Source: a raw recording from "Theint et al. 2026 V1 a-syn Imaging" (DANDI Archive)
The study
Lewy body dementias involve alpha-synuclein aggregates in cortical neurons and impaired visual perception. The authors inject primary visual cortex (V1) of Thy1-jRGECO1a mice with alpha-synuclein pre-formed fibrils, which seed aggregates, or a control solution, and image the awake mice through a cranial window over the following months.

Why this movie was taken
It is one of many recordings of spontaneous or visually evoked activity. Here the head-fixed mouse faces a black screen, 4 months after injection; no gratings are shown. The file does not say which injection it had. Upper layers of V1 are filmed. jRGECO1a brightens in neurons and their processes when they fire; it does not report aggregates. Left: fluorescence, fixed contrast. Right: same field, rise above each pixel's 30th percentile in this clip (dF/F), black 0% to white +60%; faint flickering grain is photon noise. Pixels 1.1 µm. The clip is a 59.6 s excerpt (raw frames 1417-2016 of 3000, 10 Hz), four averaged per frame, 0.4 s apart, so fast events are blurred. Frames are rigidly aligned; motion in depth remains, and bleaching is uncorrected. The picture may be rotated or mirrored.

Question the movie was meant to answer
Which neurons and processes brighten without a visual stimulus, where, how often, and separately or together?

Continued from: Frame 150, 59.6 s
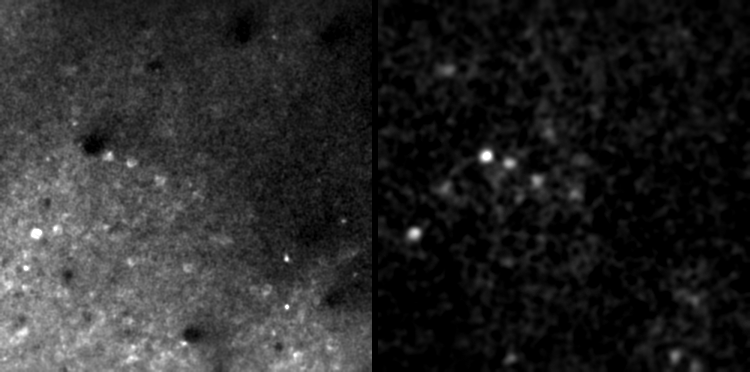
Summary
Excitatory neurons in upper V1 kept firing with only a black screen in view, so recurrent cortical, thalamic or arousal-related input probably drove them. Spikes admit calcium, which brightens jRGECO1a; in V1 of these mice the signal halves in about 0.11-0.18 s (PMC6181368), so rises lasting over a second mean continued spiking. Most activity was sparse: single neurons burst while their neighbours stayed near baseline, as at 2.4, 6.4, 28.4 and 51.6 s. The same neurons often returned: one between the left vessel and mid-field at 2.4, 9.6, 39.2 and 51.6 s, a lower-middle one at 3.2, 24.0 and 50.8 s, and a left one at 0.8, 38.0, 43.2, 54.4, 56.8 and 59.6 s. Somata near the lower-right vessel were recruited with their neuropil, most clearly at 2.8, 9.2 and 24.0 s, and in staggered order at 21.2-22.4 and 53.6-54.4 s. The broadest event, at 26.8 s over the left and lower field, broke into staggered firing by 28.0 s. Neuropil also fell abruptly across the field, by 5-14%, as at 1.6, 10.0, 32.8, 43.6 and 55.2 s. Cells and vessels stayed in register in most of these dips, so they probably reflect loss of shared drive; a clear change of focus appears only around 26.8-30.8 s, with a slight one at 32-33 s.

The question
The movie answers this largely. About 113 cell-sized sites rise clearly, mainly in the left, middle and lower field. A typical site is active about twice in the minute and the busiest about eleven times. Three or four are raised at once on average, and none in about one frame in seven. They brighten alone or in small groups with changing partners (8.8, 43.2, 59.6 s). Only at 26.8-27.6 s are more sites active together across the field than their separate rates predict. Neuropil rises with local or broad recruitment (2.8, 26.8 s), sometimes in the upper field alone (18.8, 34.0 s), but individual dendrites and axons are rarely resolved. Synchrony finer than 0.4 s is unknown, and the dim upper right may hide activity. Nothing here identifies the injection or its effect.

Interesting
1. Neurons near the lower-right vessel are recruited repeatedly, in varying order. Their joint activity exceeds chance, less strongly once field-wide changes are removed, so they may share local input. I am fairly confident in the recurrence, less in the cause. Shuffled correlations over all 3000 frames, with pupil and running records, would test it.

2. Several compact puncta, notably two near the lower-right vessel, stay bright throughout and do not follow the neuropil. They are probably sensor accumulated in lysosomes, which is reported in Thy1-jRGECO1a mice (PMC6181368) and co-localizes with LAMP-1 in virally labelled V1 (PMC4846379). Autofluorescent lipofuscin would look similar. I am confident that they persist, less in what they are. Spectral imaging and LAMP1 staining would separate these.

3. The abrupt neuropil dips are the clearest whole-field signal. Unsaturated puncta dim only about a third as much, so a simple loss of light does not explain them, and similar dips occur in another session of this mouse and in another mouse. Blood-volume changes can alter two-photon signals in V1, by about 1% on average at running onset (PMC12119086), and may add. Confidence in a neural cause is moderate. A calcium-independent second channel would test it.

